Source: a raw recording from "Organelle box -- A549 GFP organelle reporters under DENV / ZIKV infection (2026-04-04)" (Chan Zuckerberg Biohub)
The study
Live human lung adenocarcinoma A549 cells, each well carrying one GFP-tagged organelle marker, were imaged in 3D every 6 h on a spinning-disk confocal, either uninfected or infected with Dengue or Zika virus. The collection lets organelles be compared across conditions, with one well per condition for this marker.

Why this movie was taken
It is one of nine fields from the Dengue well (D5) of the PEX3 line, not chosen for what it shows, so it may be uneventful. Left: GFP-tagged PEX3, a peroxisome marker, as a maximum projection that may not span the full cell depth, shown with gamma 0.7; the brightest parts can saturate. Right: label-free phase of the same field, one plane. Scale 0.352 µm per pixel. There are only 4 frames, at 0, 6, 12 and 18 h after the first; filming began a few hours after virus was added, dose not given. Later frames had no cells in focus and were cut. No channel reports which cells are infected. Cells can move, divide or detach unseen between frames. Bleaching, drift and focus are uncorrected.

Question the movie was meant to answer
Do the amount, brightness or arrangement of the peroxisome signal, or the cells' shape and number, change over 18 h in the Dengue-infected well, and if so how?

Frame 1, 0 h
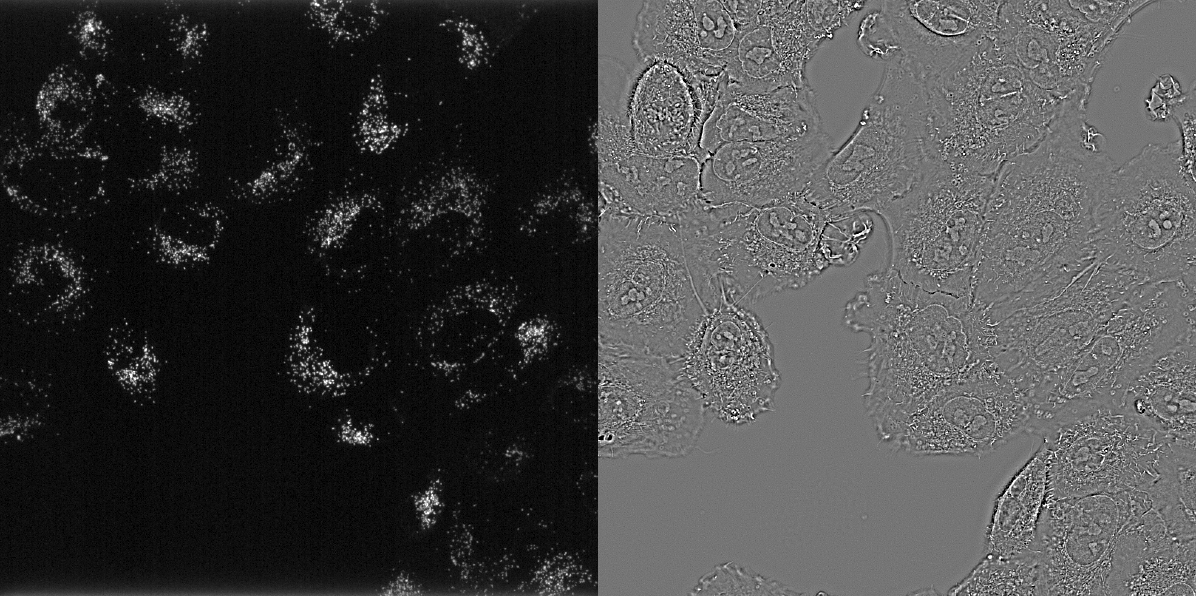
These A549 lung epithelial cells each carry many small peroxisomes, marked by GFP-tagged PEX3. PEX3 sits in the peroxisomal membrane and docks PEX19, the chaperone that delivers newly made membrane proteins. Peroxisomes shorten very-long-chain fatty acids, help make ether lipids and handle hydrogen peroxide. They also carry MAVS, which relays detection of viral RNA into interferon signalling. In other work, including in A549 cells, flavivirus capsid bound PEX19 and infection lowered peroxisome number, so this well tests whether the population thins, dims or moves as Dengue replication proceeds.

A few hours after virus addition, the peroxisome population looks intact: most cells hold abundant separate puncta, with no widespread diffuse PEX3 signal. Many cells gather them in a crescent on one side of the dark nucleus, probably held near the microtubule-organising centre by dynein-driven transport, while others spread them around the nucleus. Brightness differs between cells, which could reflect expression, cell thickness or projection depth, and cannot identify infected cells.

The cells form flat, mostly contiguous islands beside open substrate, with clear nuclei and nucleoli. A few are more compact, and several shrivelled bodies are probably dying cells or remnants, whose cause cannot be assigned to virus.

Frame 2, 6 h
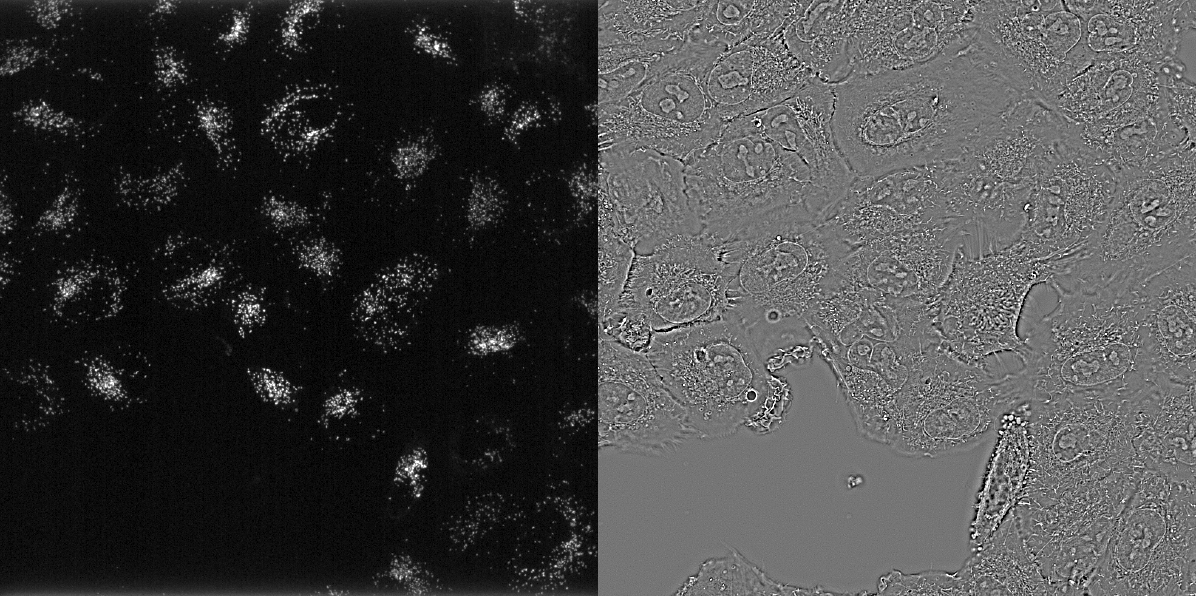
The epithelial sheet is expanding and the peroxisome population is keeping pace, with no sign of widespread loss. Over these 6 h cells have filled most of the upper clearings and advanced into the central gap, so bare substrate falls from about a quarter of the field to about a seventh, with more cells in view. Migration, spreading and division could all contribute, but no division is caught at this interval, so matching most individual cells between the frames is uncertain.

PEX3 still marks abundant separate puncta, and total signal rises by about a fifth. Cytosolic haze is limited to one faint cell at the margin, much as at 0 h. More cells now hold their peroxisomes in a compact patch beside the nucleus, though crescents and rings persist and the average tightening is still small. Tighter crowding, which leaves each cell less spread, could explain this as well as infection could.

The narrow cell at the gap's edge has become more granular and sharply outlined, with round refractile beads at its tips, yet keeps a bright peroxisome cluster; it may be stressed or rounding up. Shrivelled remnants remain scarce, so any Dengue replication is not yet causing broad cell loss here.

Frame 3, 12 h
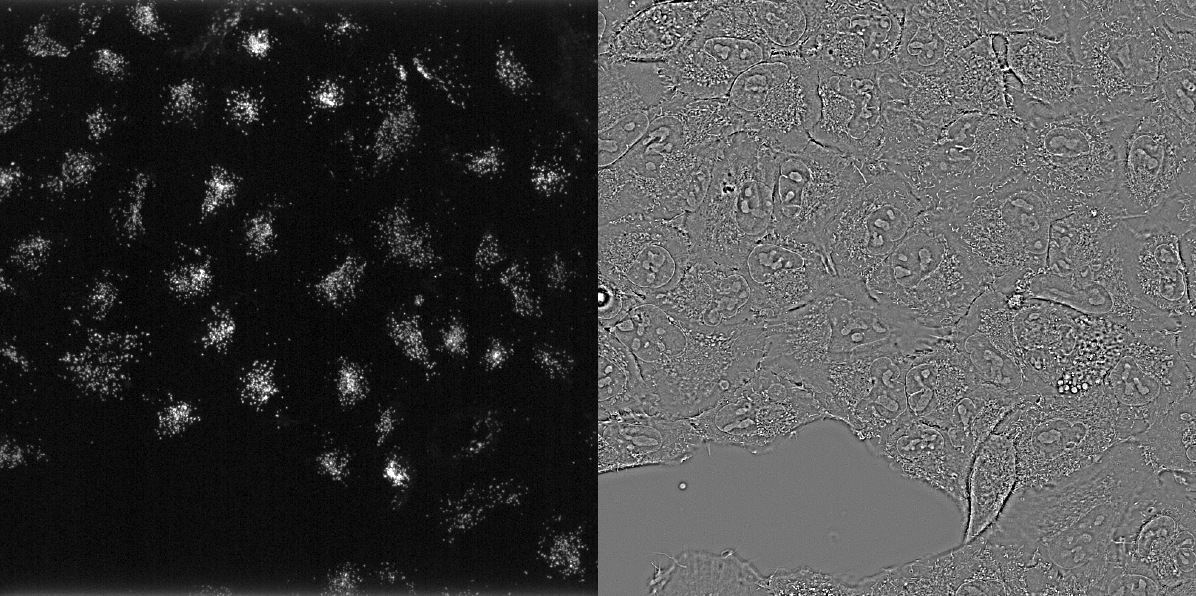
The epithelium is still growing denser and its peroxisomes remain abundant, so nothing here suggests a field-wide loss under Dengue. Cells have advanced further into the gap, and clearly more nuclei and PEX3 clusters fill the field than at 6 h. Division probably contributes along with migration, though no mitotic figure is caught.

Peroxisome clustering makes its clearest step in this interval. Most cells now hold PEX3 puncta in compact juxtanuclear patches, wide rings have become rare, and the typical patch radius (root-mean-square spread) falls from about 5.8 to 4.7 µm. Several nuclei are now indented, with the peroxisomes and other granular organelles packed into the hollow. This would fit organelles drawn toward the microtubule-organising centre as cells lose spread area, but virus-driven repositioning cannot be excluded. Most cells show only distinct puncta; cells at the margins carry a faint diffuse PEX3 haze, as single cells did earlier.

One cell in the crowded region now stands out for a cluster of large, round, refractile vesicles, perhaps lipid droplets or swollen endosomes. A single such cell is not evidence of infection.

The narrow cell at the gap's edge still lies beside the same neighbour, recognisable by its unusually dim PEX3, so it is probably the same cell. It now looks smoother and remains attached with bright peroxisomes, weakening my earlier suggestion that it was rounding up. The shrivelled remnant at the margin is gone, having probably detached.

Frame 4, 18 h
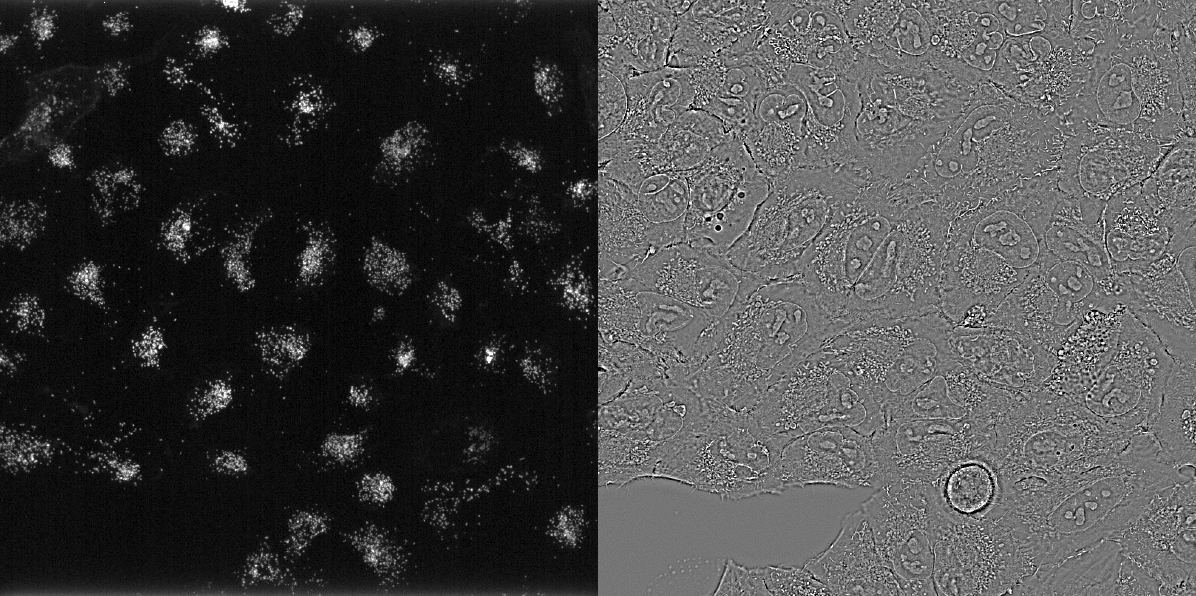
The epithelium keeps closing its gap, and peroxisomes remain plentiful at the last time point. Cells with well-marked PEX3 clusters now occupy ground that was bare at 12 h, leaving about a twentieth of the field open, and signal per peroxisome patch has not fallen. Compact juxtanuclear patches still dominate but have not tightened further, and some cells hold looser clouds or rings. Many nuclei are now lobed or kidney-shaped, with peroxisomes and bead-like granules nested in the hollow, as crowding or a swollen organelle centre beside the nucleus could produce.

A cell near the gap has rounded into a smooth sphere yet keeps a bright cluster of separate peroxisomes. It is probably the narrow cell, because it sits beside the same dim-PEX3 neighbour. Rounding for mitosis would fit, but no chromosome plate is visible and early death or detachment is possible. That neighbour has stayed dim since 0 h, which points to low expression of the marker from the start rather than progressive peroxisome loss.

The vesicle-filled region persists around its tight PEX3 cluster, but no nucleus can be assigned to it with confidence. Another cell contains dark droplets and has partly retracted edges. One large cell shows diffuse PEX3 out to its border, clearer than the faint haze in marginal cells at earlier times; high expression, mislocalised protein or autofluorescence are possible. These isolated changes cannot be tied to Dengue without an infection marker.

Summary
These A549 epithelial cells keep peroxisomes, marked here by PEX3 in their membrane, to process lipids and hydrogen peroxide and to host MAVS antiviral signalling. Motors on microtubules probably set where they lie. At 0 h, a few hours after Dengue addition, cells formed spread islands around bare substrate, about a quarter of the field. Their separate peroxisomes lay in crescents, rings or one-sided patches. By 6 h the cells had closed most of the upper clearings, and somewhat more peroxisomes sat in compact juxtanuclear patches. By 12 h the sheet was visibly denser, compact patches dominated, wide rings were rare and some nuclei had become indented around their organelles. One vesicle-filled cell stood out. By 18 h only about a twentieth of the field was bare, many nuclei were lobed, and clustering had levelled off. One cell near the gap had rounded up. Faint diffuse PEX3 marked a few marginal cells throughout and was clearest in one cell at 18 h. Growth by migration, and probably division, continued without obvious widespread death, although detached cells could be missed. Peroxisomes stayed abundant throughout.

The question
Amount: total PEX3 signal rises by about 55% over 18 h, roughly in step with the cells in view, and the typical signal per peroxisome patch does not fall. Three uninfected fields also rose, by about 20 to 60%, so there is no sign of Dengue-linked loss. Projection depth, focus and bleaching could hide moderate change, and this may be too early: published losses were measured later, for example 60 to 70% fewer peroxisomes 48 h after Zika infection of fetal astrocytes (PMC6678468).

Arrangement: crescents and rings give way to compact patches, whose typical radius shrinks from about 6.0 to 4.7 µm, mostly between 6 and 12 h. Uninfected cells also lose rings as they crowd, but less consistently. At 18 h their patches were 5.1 to 6.4 µm in three fields, against 4.7 to 5.1 µm in three Dengue-well fields, even where the uninfected sheet had closed completely. Crowding alone therefore may not explain it, but the ranges touch, there is one well per condition, and infected cells are unmarked. A Dengue effect is possible, not shown.

Cells: they become more numerous and less spread, as the 0 and 12 h frames show best. Lobed nuclei, rounded cells and vesicle-filled cells also occur in the uninfected well, so none of them identifies infection.

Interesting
1. Peroxisomes compacted as the sheet grew denser, more tightly than in the uninfected fields. Reduced spreading may draw them toward the microtubule-organising centre. Alternatively, flaviviruses gather host ER into a perinuclear replication compartment (PMC10754076), which might crowd peroxisomes beside the nucleus. The change is clear, the difference between wells suggestive. Replicate density-matched wells, with viral antigen and microtubule staining, would separate these.

2. The vesicle-filled region at 12 and 18 h coincides with an unusually tight, bright PEX3 cluster. Vesicles may squeeze the peroxisomes together, or peroxisomes may contact lipid droplets. The overlap is fairly certain, but no nucleus can be assigned to it. Lipid-droplet and endolysosomal dyes with a membrane marker would test this.

3. The cell rounded at 18 h retains many separate peroxisomes. If mitotic, it could pass them to both daughters; if dying, its peroxisomes outlast rounding. Its dim-PEX3 neighbour shows that brightness can differ stably between adjacent cells from 0 to 18 h, so one dim cell is not a sign of virus. DNA and caspase reporters imaged every few minutes would decide the rounded cell's fate.

